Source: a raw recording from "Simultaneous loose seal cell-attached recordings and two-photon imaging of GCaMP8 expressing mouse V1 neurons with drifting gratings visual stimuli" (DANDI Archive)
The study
The authors test how quickly and sensitively green calcium sensors (jGCaMP8s/m/f, jGCaMP7f, XCaMP-Gf) report action potentials, combining two-photon imaging with loose-seal recording of one neuron in layer 2/3 of mouse primary visual cortex.

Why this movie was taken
It is one recording of many, not chosen for what it shows. A lightly anaesthetised male mouse (479115) expresses AAV-delivered jGCaMP8m, which brightens as calcium rises in cell bodies and neuropil; logged depth 136 µm. The pipette-recorded pyramidal neuron is about 69% from the left and 49% from the top of each panel. Top: fluorescence, fixed contrast. Bottom: dF/F against each pixel's 25th percentile in the clip, black -14.8% to white +75.9%, more smoothed, dim pixels damped. Pixels 0.42 µm. The 59.52 s excerpt has 243 frames, each averaging 30 raw frames (122 Hz; about 0.25 s), so fast kinetics are blurred. Authors' motion correction; no bleaching correction stated. Full-field gratings (1 Hz) last 2 s, starting every 4 s from 1.7 s: 45, 315, 0, 270, 0, 315, 135, 135, 315, 0, 225, 180, 0, 45, 225° (last cut off). Pipette spikes (approximate): 7.6, 8.2, 9.0-9.3, 9.6, 14.0-14.2, 40.3-40.5, 44.3, 57.6 s.

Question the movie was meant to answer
Does fluorescence in the recorded neuron, other cells or neuropil change, and how do any changes relate in time to spikes and gratings?

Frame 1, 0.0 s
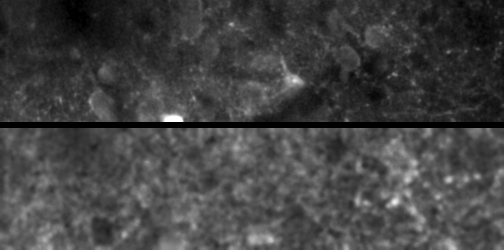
This is layer 2/3 of mouse visual cortex, where pyramidal cell bodies sit in a dense felt of dendrites, axons and synaptic boutons, the neuropil. A spike opens voltage-gated calcium channels; calcium enters, binds the calmodulin part of jGCaMP8m and brightens it until pumps and buffers restore rest. In neuropil, the signal pools many axons and dendrites, so it can rise while a given soma stays silent. The loose-seal pipette counts the recorded neuron's spikes directly, and the gratings test whether orientation- or direction-tuned input drives it and its neighbours.

No grating has appeared yet and the pipette logs no spike until 7.6 s. The recorded neuron is a modest, rounded soma with a slightly brighter rim, consistent with sensor kept mostly in the cytoplasm, and it does not stand out in dF/F. A brighter neighbour with a tapering process and a saturated body at the field edge may hold more sensor or resting calcium; brightness alone cannot say which. The neuropil is not silent: much of it lies somewhat above its own low-percentile baseline, most strongly in small spots and a patch beside the recorded cell. That probably reflects spontaneous axonal and dendritic activity, though early bleaching could raise the whole field.

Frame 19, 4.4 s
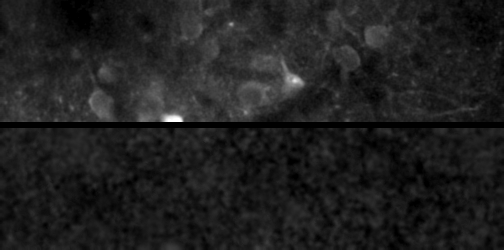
The neuropil is cycling between brief bouts of shared activity and quiet. Its raised calcium signal falls close to baseline within 0.7 s, rises broadly at 2.2 s during the 45° grating, dips by 3.0 s, rises in finer spots near grating offset at 3.7 s, and is low again by 4.4 s. This rapid fall and return argues against early bleaching as the main cause of the opening brightness.

The bouts probably reflect many axons and dendrites firing together and then clearing calcium. At least one bouton-like spot to the right of the recorded cell, bright at the start, lights up again at 2.2 s. The first rise fits a visual response, but the pre-stimulus bout shows that spontaneous, state-like activity under light anaesthesia could do the same; small axial brain motion could also contribute.

The recorded neuron shows no distinct rise, matching its lack of spikes. Its upper neighbour stays dark inside a ring of active neuropil at 3.7 s, so local input need not make a soma fire.

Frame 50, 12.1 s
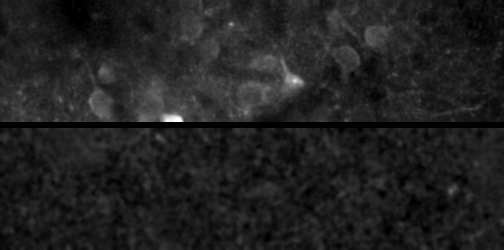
The recorded neuron now fires, and its calcium follows its spikes each time. At 7.6 s, with two spikes in the last moments of 315°, its soma jumps by about 20% and its stubby process, probably a proximal dendrite, by almost 40%, within one frame. A smaller rise at 8.4 s follows the single 8.2 s spike. A larger one builds from 9.1 s through the 9.0-9.6 s spikes and peaks near 34% at 9.6-9.8 s. The rim outshines the centre, as expected for sensor excluded from the nucleus. By 10.8 s calcium has largely cleared.

The neuropil is deeply quiet until 315° begins at 5.7 s, then rises about 20% within half a second, which fits visual drive. A short neurite right of the recorded cell brightens with this grating and again at 7.6-7.9 s.

Other somata join the recorded cell: one beside the saturated body at 7.6 s, one at the lower field edge at 8.4 s and from 9.1 s, and one just above it from 9.1 to 10.3 s. The later group starts in the gap before 0° (9.7 s), so a shared spontaneous bout is likelier than 0° drive. At 10.8 s, during 0°, its upper-right neighbour and the soma beside the bright tapering cell rise weakly; all are quiet by 12.1 s.

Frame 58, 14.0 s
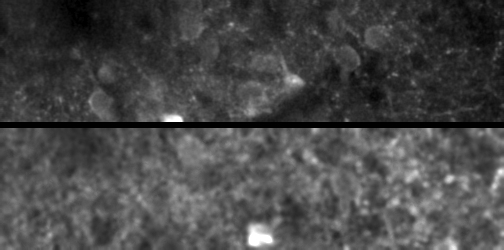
One pyramidal neuron fires strongly in the gap, then much of the local network becomes active after grating onset. The upper-field soma brightens by about 75% at 12.8 s, with calcium in its cytoplasmic rim and branching dendrites; it probably fired a burst. The dendrites fade by 13.0 s, while the soma dims over roughly a second. Thin branches probably clear calcium faster because they have more membrane per volume. The soma beside the bright tapering cell rises more weakly at 12.5 s, so the firing is not strictly solitary.

The 270° grating starts at 13.7 s. Neuropil rises modestly at 13.8 s and broadly, to about 20%, by 14.0 s, with punctate, bouton-like spots on the right and an intense patch at the lower edge. This fits visual drive. No large soma dims as the puncta brighten, so a focus shift is not needed to explain it.

The recorded neuron spikes at 14.0-14.2 s. In earlier waves its silent soma followed the surrounding neuropil at roughly half amplitude, as expected from stray neuropil light; now it matches the neuropil, so its own calcium is probably rising underneath.

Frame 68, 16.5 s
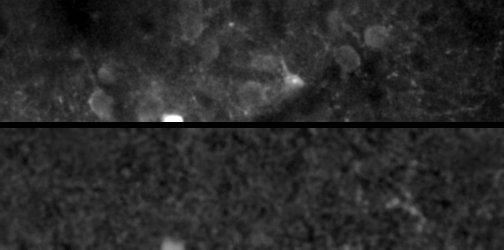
The neuropil stays active through the 270° grating, then falls almost completely to baseline between 16.0 and 16.5 s, soon after the stimulus ends at 15.7 s. This timing supports visual drive. The signal peaks at about 14.8 s, dips slightly at 15.2 s and returns by 15.5-16.0 s, perhaps following the 1 Hz grating cycle, though one shallow dip cannot establish that. The same spots light up in both peaks, probably boutons on axons repeatedly recruited. One oblique process keeps a weak signal at 16.5 s.

The recorded neuron does respond to its 14.0-14.2 s spikes: at 14.3 s its soma reaches about 25% and its stubby process about 35%, against 21% in the surrounding neuropil, then both sink below the neuropil within half a second. The wave masks most of this rise, which makes it look smaller than the one at 9.6 s. Its upper-right neighbour is a dark island, again suggesting that local input need not fire every cell.

The saturated body at the field edge behaves differently: its signal climbs steadily to about 50% at 15.7 s and is still about 30% at 16.5 s. Such slow build-up and clearance could reflect sustained firing or heavy calcium buffering by abundant sensor.

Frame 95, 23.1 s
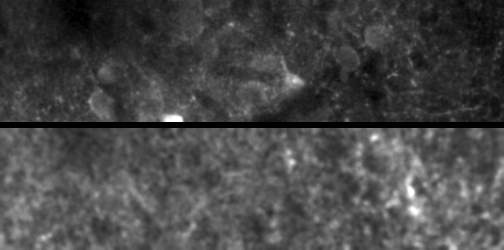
Neighbouring neurons fire one at a time in the quiet gaps, and neuropil waves follow both gratings. At 17.5-17.7 s the soma above and to the right of the recorded cell brightens while the neuropil is quiet. The rise begins before 0° starts at 17.7 s, so spontaneous firing seems likelier than visual drive. At 21.6 s, just before 315°, the soma beside the bright tapering cell jumps by about 40% and fades by 22.1 s, again against quiet surroundings.

During 0°, neuropil calcium rises briefly to about 11% at 18.2 s, falls by 18.7 s, then climbs from 19.2 s to about 18% at offset (19.7 s), rebounds at 20.4 s and clears by 20.9 s. The early peak fits visual drive; the larger late activity starts before offset and outlasts the grating, so following of the 1 Hz cycle and a spontaneous bout are both possible. During 315°, neuropil rises from quiet within 0.4 s of onset and grows to about 20% by 23.1 s, as at 5.7 s, favouring visual drive. A beaded process right of the recorded cell is recruited by 22.1 s and reaches about 70%.

The spike-silent recorded neuron and its upper-right neighbour stay below the neuropil within both waves.

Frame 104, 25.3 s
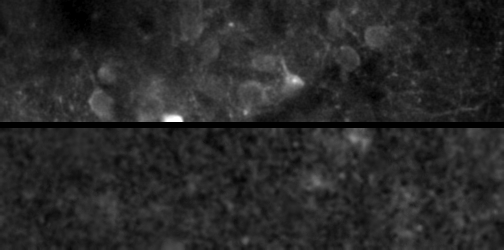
The neuropil quiets while 315° is still on, then activates again in the gap before the next grating. Calcium drops by 23.6 s, just before offset at 23.7 s, and climbs broadly again at 24.1-24.6 s. This second wave could be an offset response, but spontaneous bouts also fit. Peaks about 1-1.5 s apart neither establish nor exclude following of the 1 Hz cycle.

Individual neurites also act separately. Part of the beaded process right of the recorded cell brightens to over 60% at 23.9 s against dark surroundings, probably from activity in that axon or dendrite; having risen with both 315° gratings, it may favour that stimulus. At 24.6 s a compact structure above the recorded cell flares, perhaps a dendrite or part of a soma, stays bright for about half a second and decays by 25.3 s. At 25.1 s a patch left of the recorded cell and a bouton-like spot near the lower edge brighten briefly, as the network wave fades.

The recorded neuron is spike-silent and stays below its surrounding neuropil. Somata brighten slightly with the wave rather than dimming, so the swing is mainly neuropil activity.

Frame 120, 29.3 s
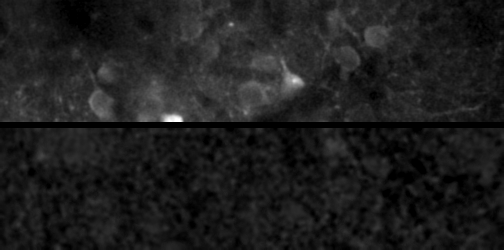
The network produces a modest neuropil wave early in the first 135° grating, weakens, and pulses once more around its end. Calcium in many axons and dendrites rises by 26.1 s, 0.4 s after onset, to about 9%, and declines to near baseline by 27.3 s. It rises again to about 11% at 27.8 s, just after offset at 27.7 s, and is quiet by 28.8 s. The first pulse fits an onset-weighted visual response, though a spontaneous bout could coincide; the second may be an offset response or spontaneous.

A short neurite segment to the right of the recorded neuron, with a spot below it, brightens far more than its surroundings from 25.8 s, reaching about 50% at 26.1 s, and lights up again at 27.1 s and 27.8 s. This is the process active during both 315° gratings, which share this orientation but drift the opposite way, so its input may be orientation-biased. An oblique neurite near the left edge stays active until about 28.0 s. At 28.5 s, after offset, a small process above the bright tapering cell flares alone.

The recorded neuron stays spike-silent and shows no somatic rise.

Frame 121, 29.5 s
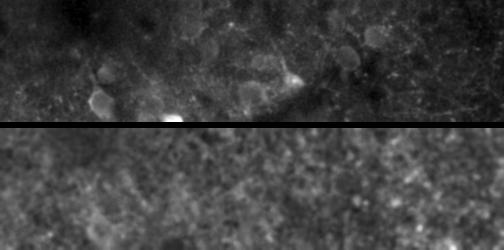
The network enters another broad bout of neuropil activity, and it starts before the second 135° grating. Within one frame, calcium goes from near baseline to about 14% across the tissue, about 0.2 s ahead of onset at 29.7 s and 1.8 s after the previous offset. That makes drive by the coming grating very unlikely, since the averaging window overlaps onset by only a few hundredths of a second, and an offset response improbable; a spontaneous, state-like bout fits better. It also complicates the 135° test, because any response must now be read on top of this wave.

The strongest signals are compact spots and a short oblique segment to the right of the recorded neuron, probably boutons and a stretch of neurite. The recorded neuron, spike-silent, and its upper-right neighbour do not rise above surrounding neuropil. A lower-left soma rises to about 23% around its rim, more than the neuropil, so it may have fired within the bout.

The large somata brighten slightly together with the puncta, which fits added neuropil light better than a change of focus.

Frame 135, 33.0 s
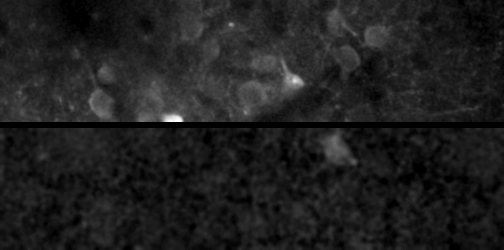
The network peaks just after the second 135° grating begins, then quiets while that grating is still on. The wave that began before onset intensifies to about 22% by 29.8-30.0 s and has largely fallen by 30.7 s. The first 135° trial also peaked early and declined, which supports an onset-weighted response here added to spontaneous activity. The short neurite right of the recorded neuron, ordinary before onset, climbs to about 70% at 30.0 s, strengthening its link with 135° and 315°.

Individual cells then activate separately. At 30.5 s the soma left of the bright tapering cell brightens strongly around its rim, probably from a spike or short burst, and is mostly cleared by 31.2 s. The same right-hand neurite fades by 31.5 s, then fires again around offset, reaching almost 60% at 32.0 s while the neuropil is quiet. At 32.5 s, after offset, a soma above the recorded neuron and another at the lower edge brighten as a weak neuropil rise fades. The upper soma and its proximal process remain raised at 33.0 s.

The recorded neuron stays spike-silent, with no distinct somatic rise.

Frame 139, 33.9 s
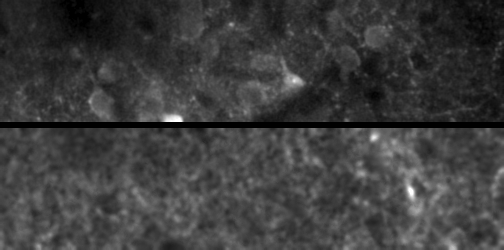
Two upper-field cells show calcium while the neuropil is quiet, then the network enters a broad wave as the third 315° grating begins. The soma above the recorded neuron is still clearing calcium at 33.2 s. At 33.4 s a rim-bright profile cut off by the upper field edge, probably a soma, flares; it is gone by 33.7 s, faster than other somata dimmed, perhaps because only part of the cell is in view or its transient was small.

Neuropil calcium lifts slightly at 33.4 s, rises across the tissue at 33.7 s, at grating onset, and reaches about 13% by 33.9 s. The neuropil also rose in both earlier 315° trials, which strengthens the case for visual drive, although the 29.5 s bout shows that spontaneous timing can coincide and frame averaging blurs the true start. The short neurite segment to the right of the recorded neuron again brightens most, to over 60%. It has now been strongly recruited by every 315° and 135° grating.

The recorded neuron stays spike-silent and does not rise above this neuropil.

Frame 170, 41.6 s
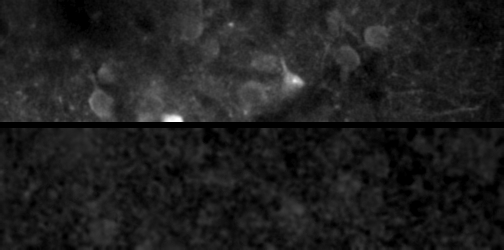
The network stays active through 315° and the following gap, pauses once, and then re-activates around 0°. Neuropil calcium is raised from 33.9 to 36.9 s, falls to baseline at 37.1 s, returns by 37.4 s, before 0° begins at 37.7 s, and persists with dips until 40.6 s. It is quiet from 41.1 s. Activity this deep into the gaps suggests a prolonged spontaneous state with visual drive added. The neurite right of the recorded neuron stays near 60-70% throughout 315°, lingers into the gap and then fades.

Individual cells fire within this state. The lower-left soma and its process reach about 50% at 36.7 s, in the gap, and again at 37.6-37.9 s, so its firing is not tied to 0° onset. A thin left-field process flares at 36.9 s, and the bright tapering cell brightens at 40.3 s.

The recorded neuron follows its three spikes at 40.3-40.5 s: its soma starts to rise at 40.3 s and at 40.6 s reaches about 35%, its stubby process almost 50%, well above the fading neuropil. Most of this clears by 40.8-41.1 s, and its faint signal at 41.6 s is probably the last of that transient.

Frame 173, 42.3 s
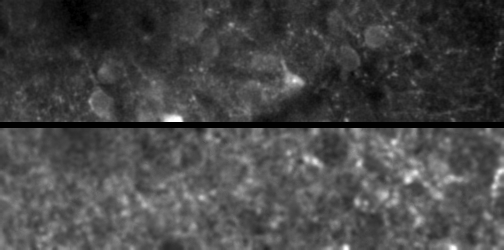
The network switches from quiet to broad activity within about half a second of the first 225° grating. Neuropil calcium is near baseline at 41.6 s and barely higher at 41.8 s, just after onset at 41.7 s. It rises across the tissue by 42.1 s and reaches about 20% at 42.3 s. This short delay from a quiet start fits visual drive better than the 29.5 s wave, which preceded its grating, though one trial cannot exclude a coincident spontaneous bout.

The strongest signals are puncta and short neurite segments right of the recorded neuron, a beaded process at the right edge, and a segment above the bright tapering cell. The same sites brighten from 42.1 to 42.3 s, probably as calcium builds in repeatedly firing axons or dendrites. The short neurite that dominated the 315° and 135° waves does not stand out now, as expected if its input prefers that orientation.

The recorded neuron is spike-silent and rises only about half as much as the neuropil; its upper-right neighbour remains a dark island. The somata do not dim as puncta brighten, so the wave looks like real neuropil activity.

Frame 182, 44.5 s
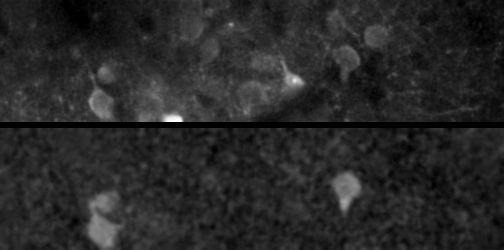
The network quiets in steps before and after the 225° grating ends, and a few neurons then fire together in the gap. Neuropil calcium stays near 20% until 43.0 s, drops to about 7-10% by 43.3 s with the grating still on, holds there for a second, and reaches baseline only at 44.5 s. The early drop resembles the early-weighted 135° responses, but rests on one trial.

At 44.3 s the recorded neuron brightens to about 30% in its rim and 44% in its stubby process, coinciding with its three logged spikes. As around 9.6 s, this falls between gratings and alongside another cell. The lower-left soma and its processes brighten even more, and that cell's upper neighbour more weakly. Most other somata stay dark; a shared spontaneous event seems likelier than grating drive.

By 44.5 s the lower-left cell's side process and a faint branch near the recorded cell have faded while the somata and the thicker stubby process stay raised, again suggesting faster clearance in thin processes. The rim-to-centre contrast also shrinks, perhaps because calcium reaches a little nuclear sensor.

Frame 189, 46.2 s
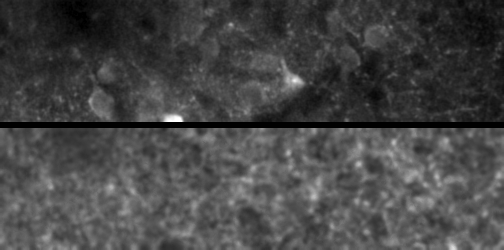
The recorded neuron clears the calcium from its 44.3 s spikes, and then the network switches on as the first 180° grating begins. Its stubby process drops from about 37% at 44.5 s to near nothing by 44.8 s, while the soma fades more gradually and is nearly at baseline by 45.3 s. The lower-left soma and its upper neighbour decay over a similar time, consistent with the brief shared event proposed earlier. The process fading first again fits faster clearance where membrane area is large relative to volume.

Isolated bouton-like spots flare on the right at 45.3 s, and two more near the bright tapering cell at 45.7 s, against quiet neuropil. These are probably individual axons or dendrites firing spontaneously.

The grating starts at 45.7 s. Neuropil calcium rises broadly by 46.0 s and to about 19% by 46.2 s, a quiet-start, short-delay pattern like that for 225°. This favours visual drive, though one trial cannot exclude coincidence. The spike-silent recorded neuron and its upper-right neighbour are now dark islands because they rise less than the neuropil around them, not because they dim.

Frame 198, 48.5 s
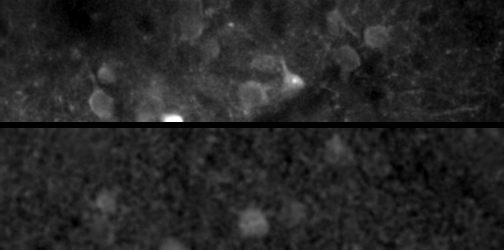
The network pulses twice during the 180° grating and then shuts off, leaving one neuron to fire almost alone. Neuropil calcium is high at 46.7-47.0 s, dips at 47.2 s, returns by 47.7 s as the grating ends, and falls sharply by 48.2 s. The peaks are roughly 1 s apart, and the dip comes about 1.5 s after onset, as in the 270° trial at 13.7 s. That repeat is consistent with following of the 1 Hz cycle, at least for some gratings. The same spots and neurites light up in both pulses, including the right-edge process also active during 225°. The soma above the recorded neuron stays near 25% even through the dip, so it is probably firing during the grating; the lower-left cell's upper neighbour also rises, to almost 40% at 46.7 s.

At 48.2 s, the soma left of the bright tapering cell brightens strongly around its rim and into radiating dendrites, probably from a short burst. A long, thin process in the left field also shows. By 48.5 s both sets of processes have faded and the soma has dimmed greatly.

The recorded neuron stays spike-silent, without a distinct rise. Faint signals in other somata at 48.5 s are mostly slow tails of activity during the grating, now visible because the neuropil has gone quiet.

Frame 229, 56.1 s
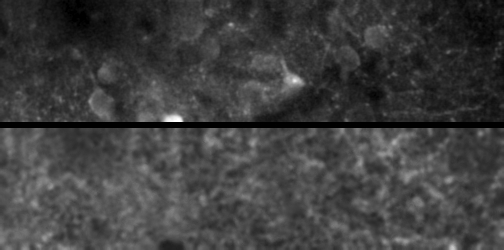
The network alternates between near-silence and broad activity, in step with the two gratings. After the isolated soma clears its calcium, the neuropil is at its quiet level at 49.7 s, rises about 20% within half a second of 0° onset, stays raised to 51.4 s and falls as the grating ends at 51.7 s. Earlier 0° trials also showed more neuropil calcium soon after onset, though from different starting levels and for different durations, so brain state probably shapes how long a response lasts. At 45° onset (53.7 s) the neuropil again leaves a quiet state, reaching 11% by 54.1 s, dips, and climbs to about 17% by 55.6 s. It is still raised at 56.1 s, after offset.

Individual cells and processes also activate. The soma beside the bright tapering cell brightens at 51.9 s, just after 0° ends. A process at the upper edge lights up alone at 53.6 s. At 54.8 s a branched process in the lower-left corner stands out, probably dendrites of an active cell at or beyond the edge, followed by a rise to about 25% in the upper of the two lower-left somata.

The recorded neuron is spike-silent and shows no distinct rise.

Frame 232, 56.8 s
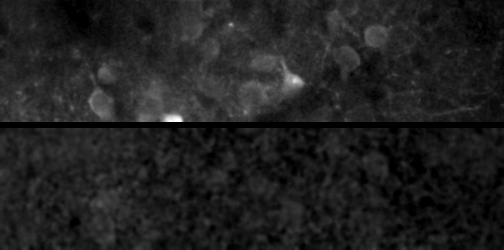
The network falls quiet after the 45° grating, mostly in a single step. Neuropil calcium is still about 14% at 56.1 s, 0.4 s after offset, drops to about 1% across the whole tissue by 56.3 s, then declines further to its quiet level by 56.8 s. Axons and dendrites have probably stopped firing together and are pumping calcium out; the step shows that sensor and clearance together can reset within about a quarter of a second.

Somata do not brighten as the puncta fade; they dim slightly too and only look more prominent because the felt around them darkens. The saturated body dims along with them. This favours a true fall in neuropil calcium over a change of focus. The long lower-right process stays visible in fluorescence with little dF/F, so its brightness now mostly reflects resting sensor.

The recorded neuron is spike-silent and shows no distinct rise. The upper-right neighbour is only faintly above its surroundings, too weak to call firing. The quiet gives the 225° repeat at 57.7 s a low starting point, if it lasts.

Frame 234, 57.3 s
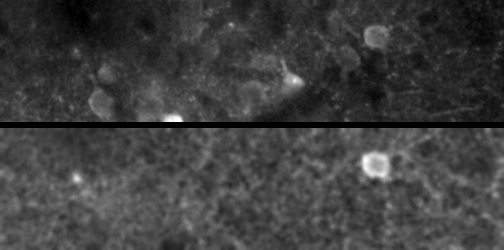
The network starts another spontaneous bout, and a neighbour of the recorded neuron fires within it before the second 225° grating arrives. Neuropil calcium rises modestly by 57.1 s and to about 14% by 57.3 s, ahead of onset at 57.7 s and over 1.3 s after the last offset, like the 29.5 s wave. The coming grating cannot have driven it, and the hoped-for quiet start for the 225° repeat is gone.

At 57.3 s the soma above and to the right of the recorded neuron brightens to about 50% within one frame, rim more than centre, probably from a burst. Faint branches nearby may be its dendrites or passing neurites. A bouton-like spot in the left field lights up at 57.1 s and persists, showing local recruitment before the soma fires. The upper of the two lower-left somata is also modestly raised.

The recorded neuron is spike-silent so far and shows no distinct rise. Other somata brighten slightly with the neuropil rather than dimming, so the bout is not explained by a shift of focus.

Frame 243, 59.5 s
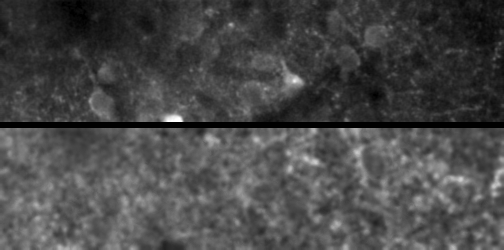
The recorded neuron and several others fire within the spontaneous bout, and the second 225° grating then arrives on an already active network. At 57.6 s, matching its three logged spikes, its soma rises to about 24% and its stubby process to 34%; at 57.8 s they peak near 35% and 47%, as large as at 9.6 s. The neighbour above and to the right is still raised at 57.6 s, a structure at the upper edge brightens, and a compact spot below flares. At 57.8 s the lower-left soma and its processes join at about 50%, just after the grating starts at 57.7 s. As around 9.6 and 44.3 s, the recorded cell fires alongside other neurons before a grating, pointing to shared spontaneous drive. By 58.3 s its signal has sunk back into the neuropil.

Neuropil calcium is already 14-17% before the grating can act, rises only slightly to 19% by 58.0 s, dips to 12% at 58.5 s and climbs again to 20% by 59.5 s. The added rise is too small to count as a clean repeat of the first 225° response, and the pattern within the grating differs. The upper-right neighbour is now a dark island edged by an active neurite.

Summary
In this patch of layer 2/3, pyramidal somata sit among axons and dendrites. Spikes open calcium channels, jGCaMP8m brightens, and pumps and buffers then restore rest. The neuropil alternated between quiet and broad waves, nearly in unison across the field. On average it rose about 18% within 0.8 s of grating onset and was quietest just before the next one, so much of it was probably visually driven. Some waves were not: those at 29.5 and 57.1 s preceded their gratings, and activity outlasted the grating at 35.7-37.0 s. Brain state under light anaesthesia probably shapes the responses. In other mice, V1 neuropil also responds to gratings more reliably than neighbouring somata, especially under anaesthesia (PMC5519560).

Individual somata activated briefly, often while the neuropil was quiet (12.8, 17.7, 21.6, 33.0, 48.2 s). The recorded neuron brightened with every logged spike group and cleared most of the signal within about a second. When silent it followed the neuropil at roughly half amplitude, probably stray neuropil light, and so looked like a dark island. Somata did not dim in waves, so a focus shift is not needed to explain them, though a small one cannot be excluded.

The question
The movie answers largely yes: fluorescence changes in all three compartments. The recorded soma rises at 7.6, 8.4, 9.1-9.8, 14.0-14.3, 40.6, 44.3 and 57.6-57.8 s, in the same frame as its logged spikes or the next. Its dF/F is about 12% after a single spike, 20-25% after two and 30-35% after three or more; the 14 s response is partly hidden by neuropil. No comparable rise occurs without spikes. Its spikes at 7.6 and 14.0-14.2 s fall within gratings (315°, 270°), the rest between or before them, so no orientation drive is shown. Other somata also fire mostly in gaps. Neuropil rises soon after onset in all 15 gratings, weakly in some and on top of existing activity in others. Frame averaging, few repeats and spontaneous bouts limit timing and tuning.

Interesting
1. The recorded neuron fired alongside other active somata at 7.6, 9.1-9.8, 40.3-40.6, 44.3 and 57.6-57.8 s. This could reflect small spontaneous ensembles. Confidence is moderate for co-activation and low for a fixed ensemble, because partners varied; the lower-left soma joined at 44.3 and 57.8 s but also fired without it. Long recordings without stimuli, compared with time-shuffled activity, would test it.

2. A short neurite segment and spot to the right of the recorded neuron rose, on average, 20-48% above the level predicted from neuropil during all five 315° and 135° gratings, against -7 to 12% in the other ten. These two directions share one orientation, so the process probably carries orientation-selective activity without strong direction preference. Confidence is fairly high for the bias, lower for its source: it could be an axon or a dendrite, and it sometimes fired in the gaps after these gratings. Many randomised repeats, and tracing the process to its cell, would test it.

3. Thin processes dimmed before their somata at 12.8-13.0 s, 44.5-44.8 s and 48.2-48.5 s, probably because high surface-to-volume ratio speeds calcium extrusion. Between 44.5 and 44.8 s the recorded cell's process lost over 80% of its excess signal while its soma lost about 40%. Confidence is moderate, since quarter-second averaging is coarse. Unaveraged frames and a calcium-insensitive red label would separate clearance from motion.

